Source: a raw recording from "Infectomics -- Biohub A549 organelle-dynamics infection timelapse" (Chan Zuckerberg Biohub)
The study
Live A549 human lung adenocarcinoma cells carrying a fluorescent organelle reporter are filmed on Mantis, a combined label-free and light-sheet microscope, with or without virus. With this marker the archive has 8 uninfected fields (wells B1, B3) and 8 dengue fields (MOI 5; wells B2, C2).

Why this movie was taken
It is one of the uninfected control fields, with no virus or vehicle added, for comparison with the dengue fields. It was not chosen for any event and may be uneventful. Top panel: green, SEC61B (endoplasmic reticulum). A viral sensor (magenta) is listed, but this well shows only background there, so its cells appear to lack it. Bottom panel: label-free phase of the same field, one plane. 0.189 µm per pixel; 125 frames, 10 min apart, from 4 h to 24.67 h after the other wells were infected (assuming the archive's 'hours post perturbation' marks the first frame). The fluorescence is a projection that may not span the cells' whole depth, reduced in size, at gamma 0.7 and fixed contrast; the brightest parts can saturate. Bleaching, drift and focus were not corrected, so brightness changes need caution. Fields of one well can overlap.

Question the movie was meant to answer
Without virus, how do the SEC61B signal, cell shape, movement and cell number behave over about 20 h?

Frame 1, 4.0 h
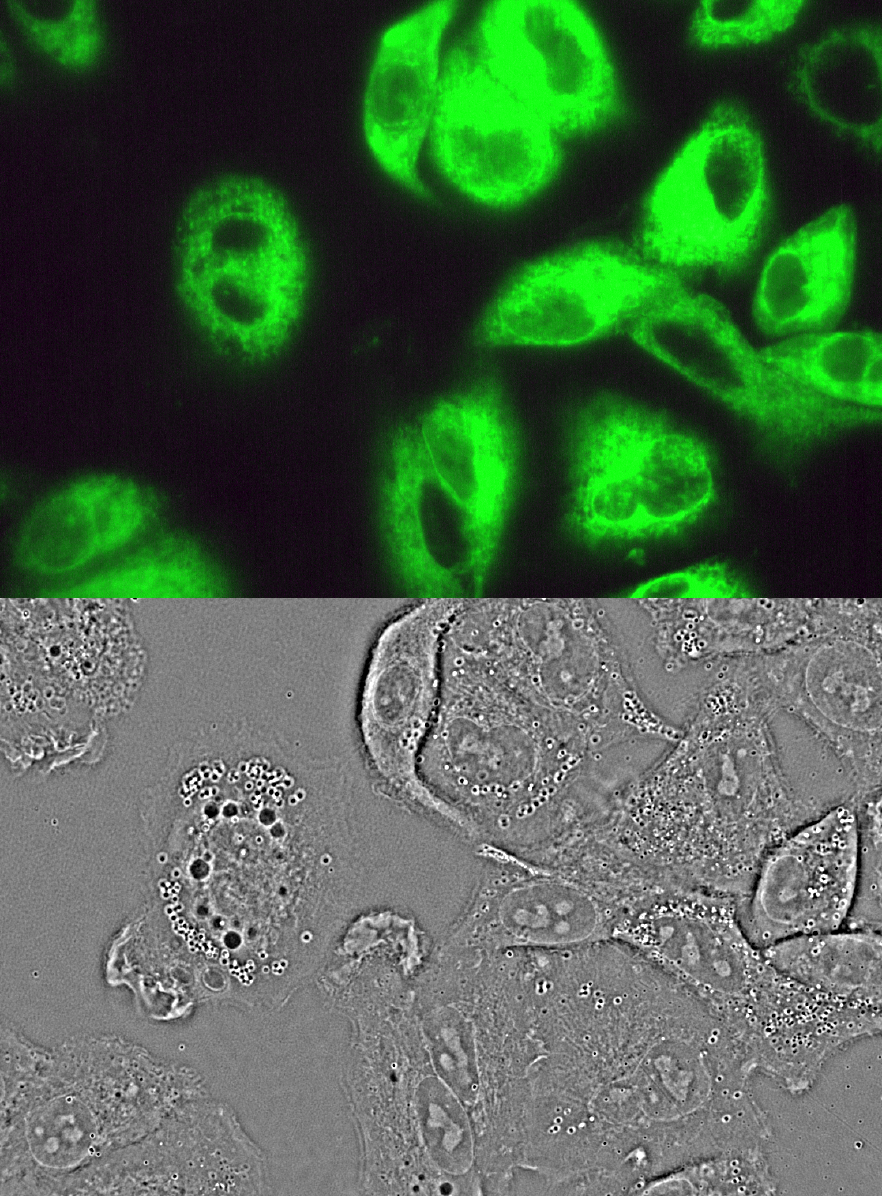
These A549 cells, a lung adenocarcinoma line with alveolar type II-like traits, carry labelled SEC61B, a subunit of the translocon through which newly made secretory and membrane proteins enter the endoplasmic reticulum. The ER is one continuous membrane system: the nuclear envelope, denser membranes around the nucleus, and a tubular network reaching outward. Dengue replicates on remodelled ER membranes, so this uninfected field will show how much the ER, cell shape, movement and number change without virus.

At the start the cells look like a healthy, subconfluent interphase population. Most are spread and touching neighbours, their nuclei hold clear nucleoli in phase, and none is rounded for mitosis or blebbing. SEC61B outlines many nuclei and is densest beside them, then thins outward, leaving the flattest lamellae almost unlabelled, probably because little ER reaches them or the projection misses it. Its level differs greatly between neighbours, probably from uneven reporter expression and cell thickness; saturation hides structure in the brightest.

Two cells have unusual nuclei: the isolated cell has two SEC61B-poor compartments, suggesting two nuclei or lobes, and another has a large and a small compartment, each rimmed by SEC61B. The isolated cell also carries many refractile vesicles, possibly lipid droplets or lamellar bodies, and a ruffled edge, suggesting active membrane protrusion.

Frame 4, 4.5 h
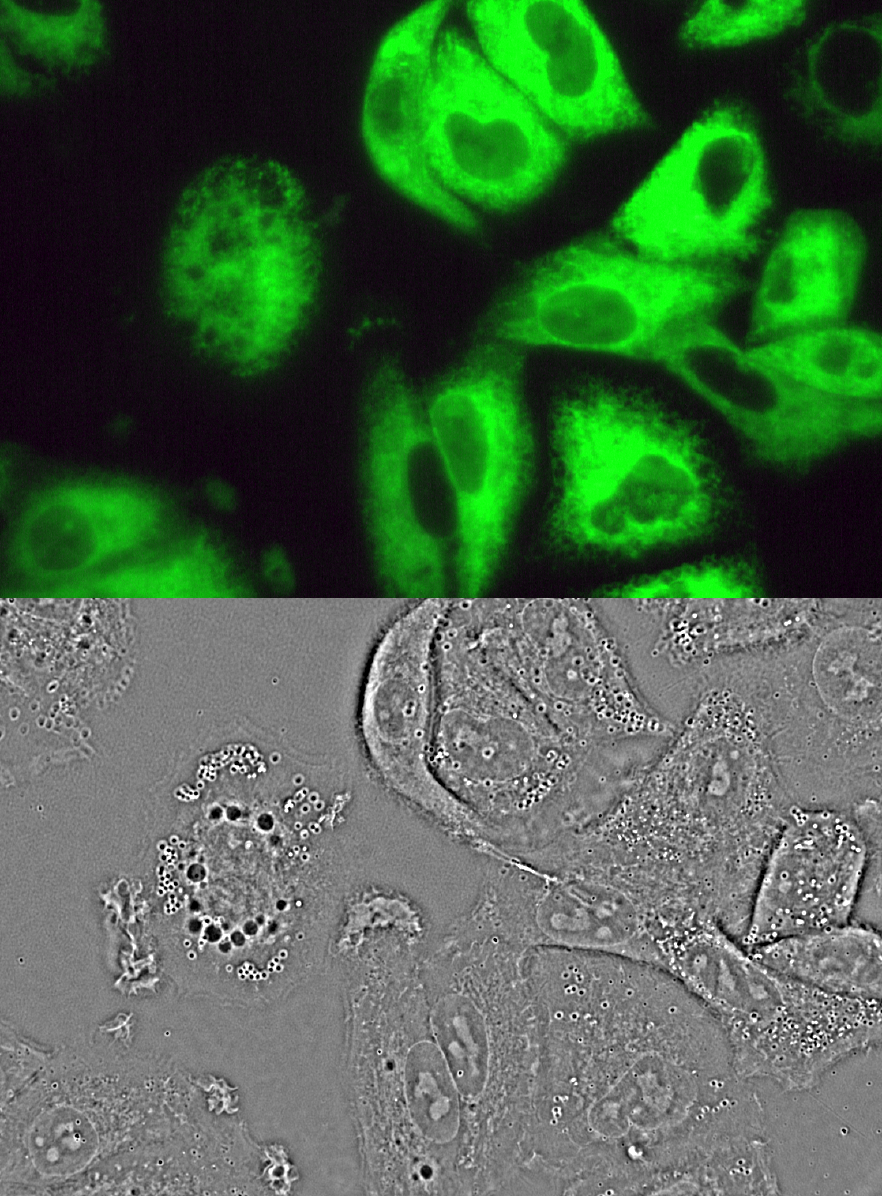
The cells are testing their free edges with short-lived actin-driven ruffles, while cell number stays steady and nothing visible divides or dies. The isolated cell's large ruffle collapses within 10 minutes and new ones form by 4.5 h; the elongated pair loses its ruffle and rebuilds it, and cells at the lower left raise several. Ruffles are mostly at cell-free borders, as expected if contact suppresses protrusion. The crescent-shaped cell lengthens its tail along its neighbours with SEC61B-labelled ER following into it, and the compact refractile cell turns from pointed to block-like, probably through cortical contraction or altered adhesion.

The isolated cell's vesicle clusters spread and regroup, suggesting motor-driven transport. Its two SEC61B-poor compartments fade into a mesh with small gaps, so two nuclei is now less certain; a focal shift could explain this. In the other unusual cell, the compartments now appear joined, favouring one lobed nucleus. Sharper nuclei elsewhere likewise probably reflect focus, not ER remodelling.

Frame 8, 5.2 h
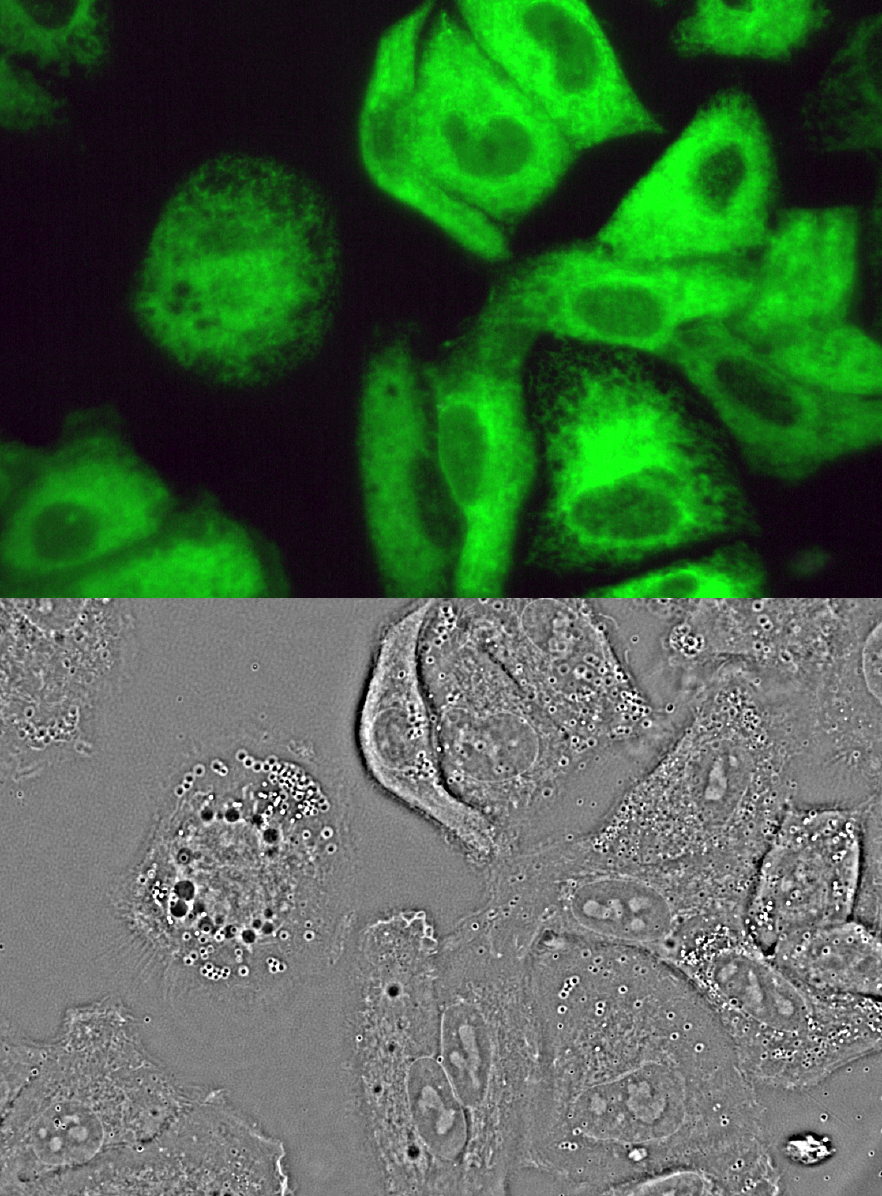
The cells keep exploring their free edges without dividing, dying or changing in number. The isolated cell loses its ruffle by 4.7 h, builds a larger one by 5.0 h and has lost it again at 5.2 h, while its ER-filled body broadens, suggesting slight spreading. Its largest dark vesicles coincide with round SEC61B-poor holes, so they probably exclude the ER; this weakens the two-nuclei reading further. Small vesicles ring the cell, then regroup on one side by 5.2 h.

The crescent-shaped cell reverses its earlier extension: its thin tail tip pulls back, leaving a blunt, thicker arm filled with ER, probably through detachment and actomyosin contraction. A lower-left cell advances a protrusion that SEC61B enters.

In the large flat cell, a peripheral ER network appears within 10 minutes in territory it already covered. Neighbouring nuclei blur simultaneously, favouring a lower focal plane over ER growth. Its nucleus now looks like one smooth oval, supporting a single nucleus.

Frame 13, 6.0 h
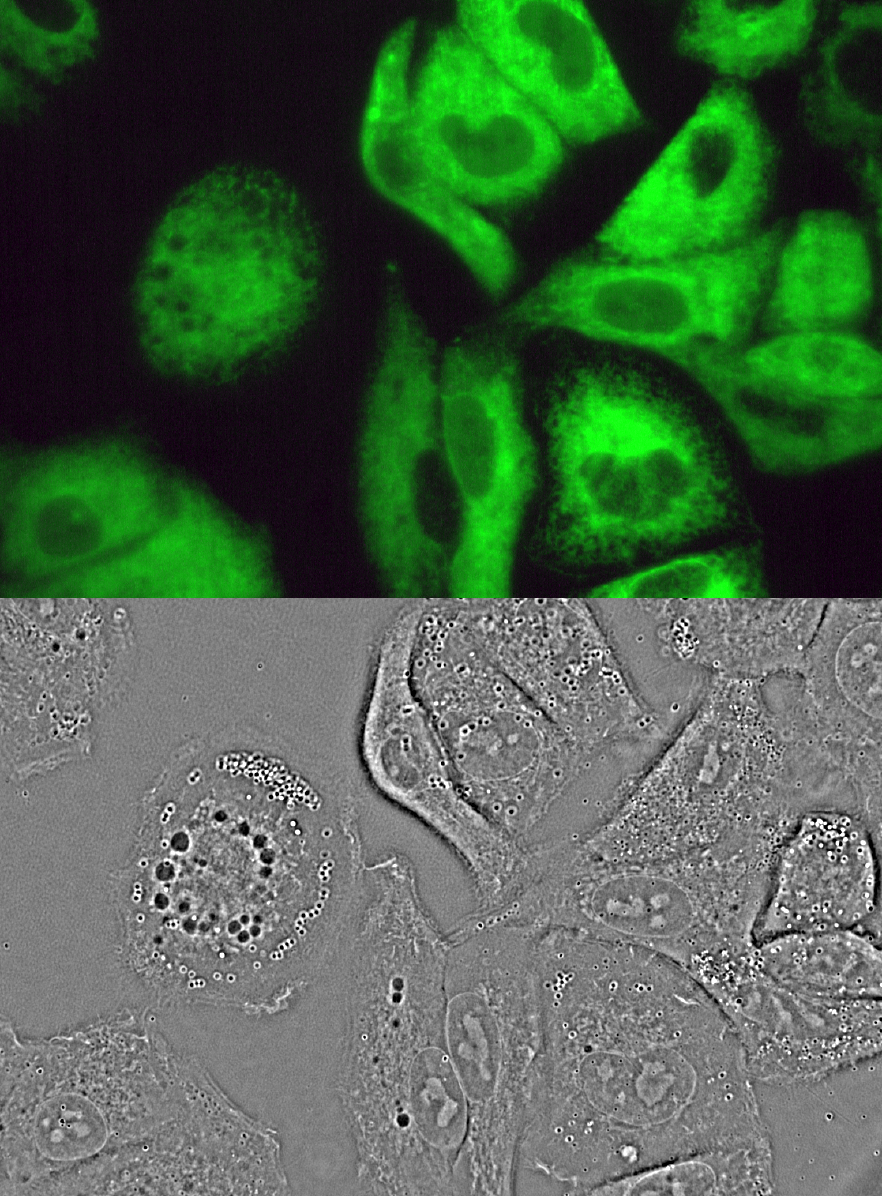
The cells are now turning some of their edge exploration into sustained extension, still with no visible division or death. The left cell of the elongated pair advances steadily into the gap above it: its ruffled, blunt front becomes a pointed protrusion by 5.7 h, and SEC61B fills it to the tip by 6.0 h, probably as ER follows microtubules into newly attached territory. The crescent-shaped cell also re-extends its lower arm, reversing its earlier retraction.

The isolated cell throws large ruffles from one side at 5.5–5.8 h, then shows a broad, mostly ER-poor lamella around its body, with only a small ruffle left. Its large dark vesicles hold a ring around the cell centre while small ones crowd the periphery.

In the large flat cell, dense ER indents the nuclear outline from 5.7 h onward. The smooth oval at 5.2 h was therefore weak evidence for a simple nucleus; a lobed nucleus, or two pressed together, remains possible, with focus or rotation altering the view.

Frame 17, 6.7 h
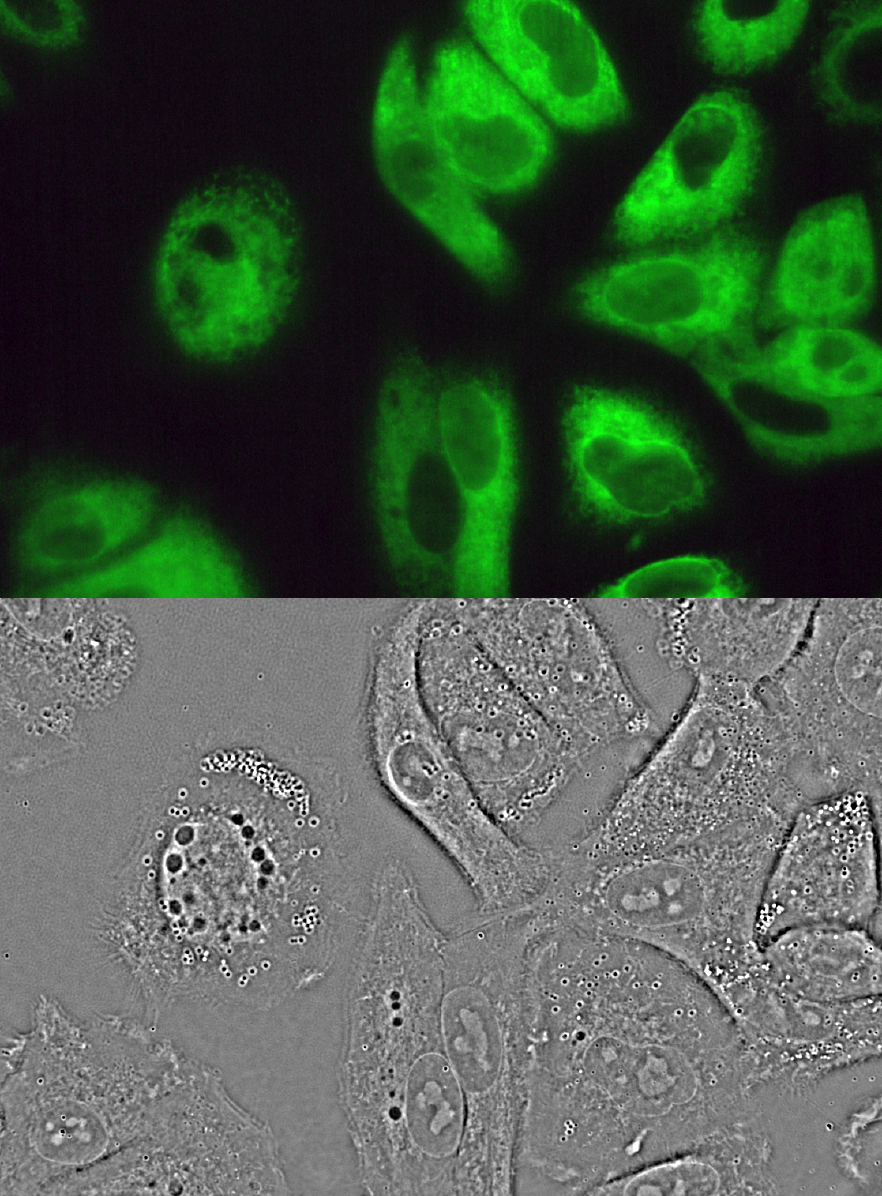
The crescent-shaped cell is spreading: its body and lower arm broaden, and its nucleus becomes clearer in phase as the heavy edge contrast weakens, as expected if relaxing cortical tension or new adhesions let it flatten. Elsewhere protrusion remains transient. The isolated cell raises a large ruffle at 6.5 h that is gone by 6.7 h, while the elongated pair's left cell keeps its pointed front with no clear further advance. No cell visibly divides or dies.

Peripheral SEC61B falls in many cells while nuclear rims sharpen and phase outlines hold, so a higher fluorescence focus, rather than ER retraction, is the likely cause. This plane shows the large flat cell's nucleus with a deep cleft between a small and a large compartment, favouring a lobed nucleus or two overlapping ones. The isolated cell's SEC61B-poor compartments also return, the clearest lying inside the vesicle ring rather than on a dark vesicle. My vesicle explanation therefore does not cover them all, and a second nucleus or lobe remains possible.

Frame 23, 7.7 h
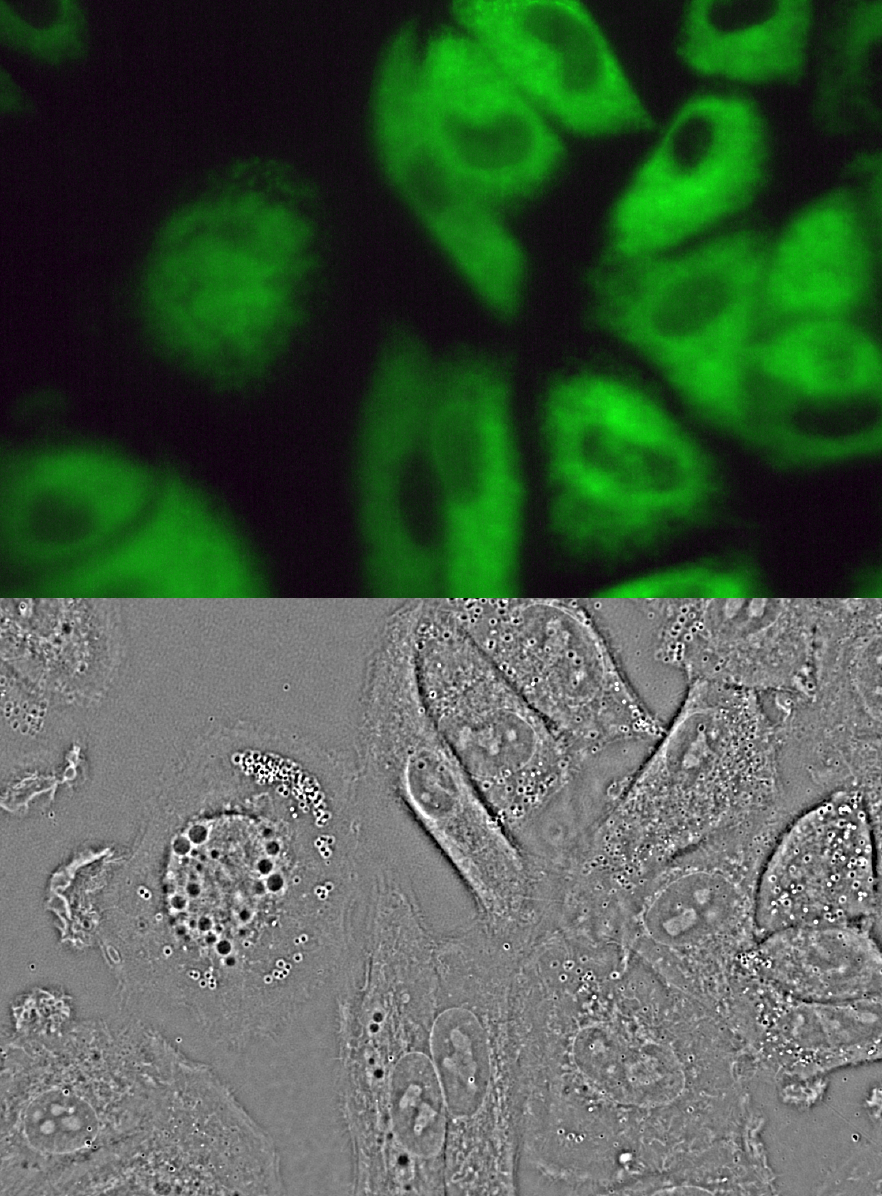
The isolated cell is spread but not polarised: its ruffles form and collapse at different sides within 10 to 20 minutes, so actin-driven protrusion never settles into one front, and the cell body and its ring of large dark vesicles stay put. By contrast, the cell with the oval nucleus near the centre of the cluster is repositioning. From about 7.2 h its nucleus shifts away from the elongated pair and tilts, while its dense ER withdraws on that side and fills the opposite end, probably as actomyosin and microtubule forces move nucleus and ER together. Thin, nearly SEC61B-free membrane now textures the neighbouring gap, after a brief ruffle there at 7.0 h.

The crescent-shaped cell's lower arm broadens and its nucleus shifts slightly toward it. In phase, the large flat cell's nucleus now has one continuous outline, favouring a single lobed nucleus. Nuclear rims blur field-wide, especially at 7.7 h, so focus loss best explains the softened ER. No division or death is visible.

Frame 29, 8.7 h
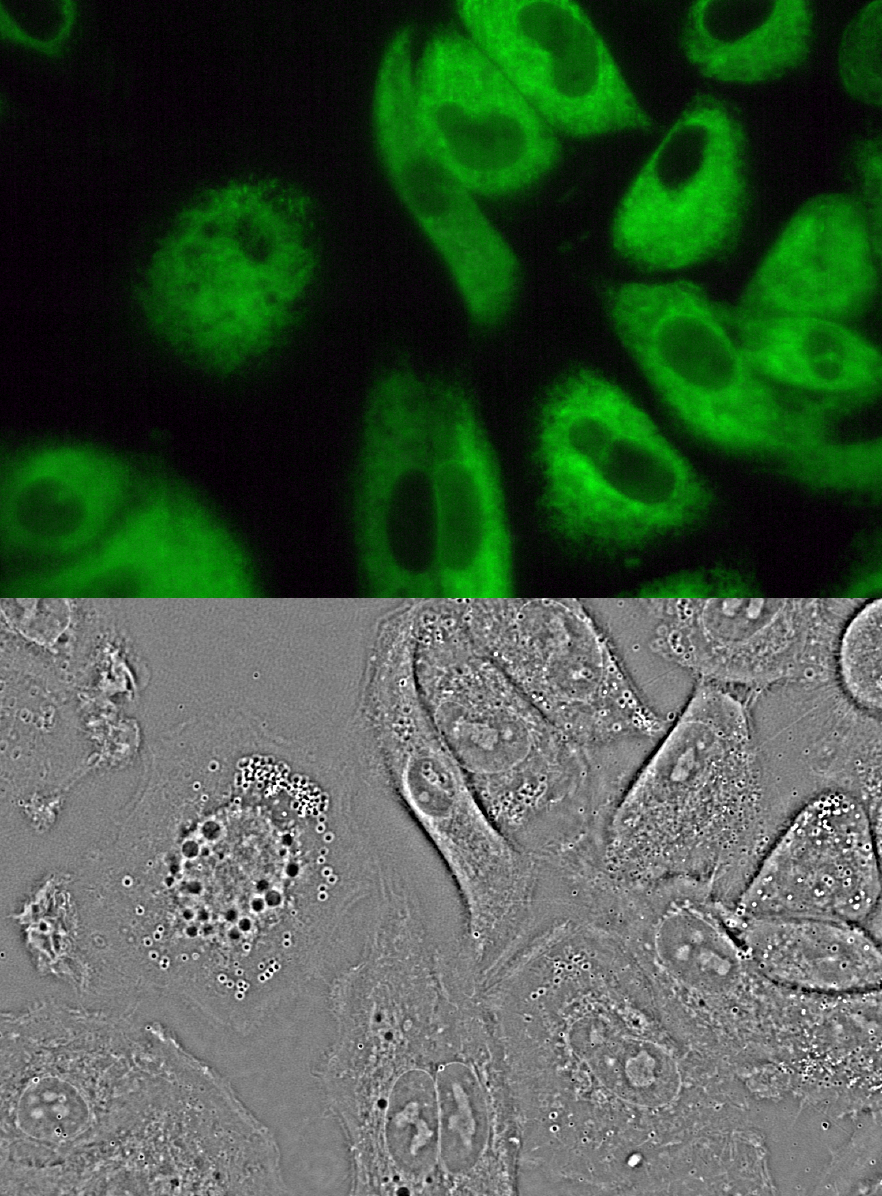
At the field's edge, a flat cell partly out of view rounds up. From about 8.2 h its margin pulls in, drawing SEC61B-labelled ER into a tapering arm by 8.3–8.5 h, and by 8.7 h it is a smooth, high-contrast arc around a compact, SEC61B-filled body, still tethered by radial retraction fibres. Fast rounding on fibres suggests mitotic entry, as cortical tension rises and most adhesions release, but no condensed chromosomes are visible, so detachment or death remains possible.

The oval-nucleus cell continues repositioning. From 8.0 h its nucleus turns by roughly a quarter turn, while the cell narrows along its neighbours and SEC61B withdraws from its trailing side, probably as cytoskeletal forces realign nucleus and ER with the new long axis. The cell above also compacts, opening an ER-poor gap crossed by fine strands, probably retraction fibres.

Nuclear rims return abruptly at 8.0 h, confirming that the preceding blur was focus loss. In the large flat cell, SEC61B now marks a partition between its compartments, reopening the possibility of two nuclei alongside a deeply cleft one. The isolated cell still ruffles without travelling.

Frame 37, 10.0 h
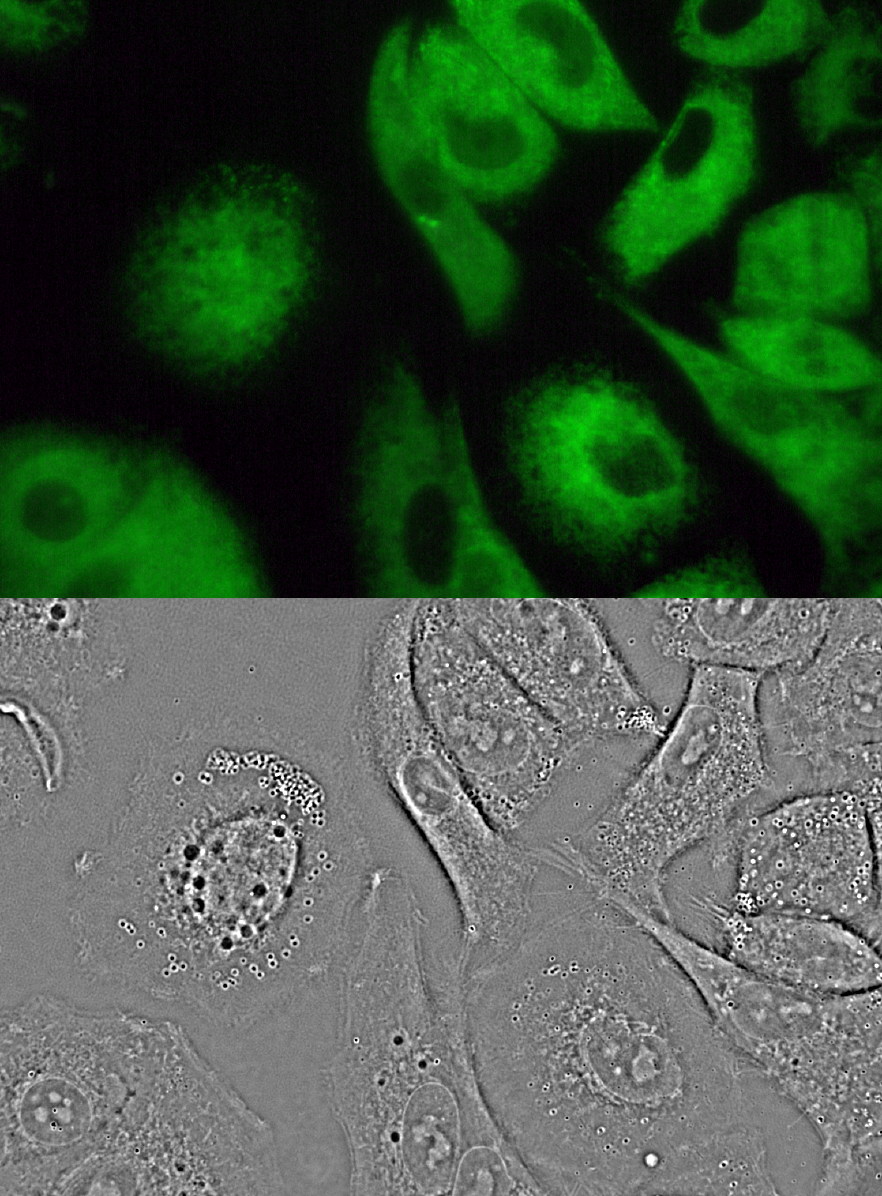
The oval-nucleus cell has turned its repositioning into polarised movement. Its blunt end near the crescent-shaped cell tapers by 8.8 h and narrows to a thin tail by 10.0 h, while nucleus and dense ER shift toward the opposite end. The tail keeps fine distal strands, probably adhesions yielding slowly as actomyosin pulls the rear in; a little SEC61B persists along it. The large flat cell probably spreads into the vacated space: its lamella broadens in phase and its angular ER mass becomes a rounder, frayed fringe.

In the elongated pair, the right cell's nucleus slides past its neighbour's, leaving a narrow tail, so even touching cells move independently.

The rounded edge cell respreads between 8.8 and 9.0 h, so it stayed round for well under an hour. The flat cell in its place shows a SEC61B-poor nucleus by 9.2 h and nucleoli by 10.0 h. Brief rounding followed by respreading with an intact nucleus fits mitosis and argues against death, though any sister lies out of view, so the division is only probable.

The large flat cell's partition fades as nuclear rims blur, leaving its nuclear number unresolved.

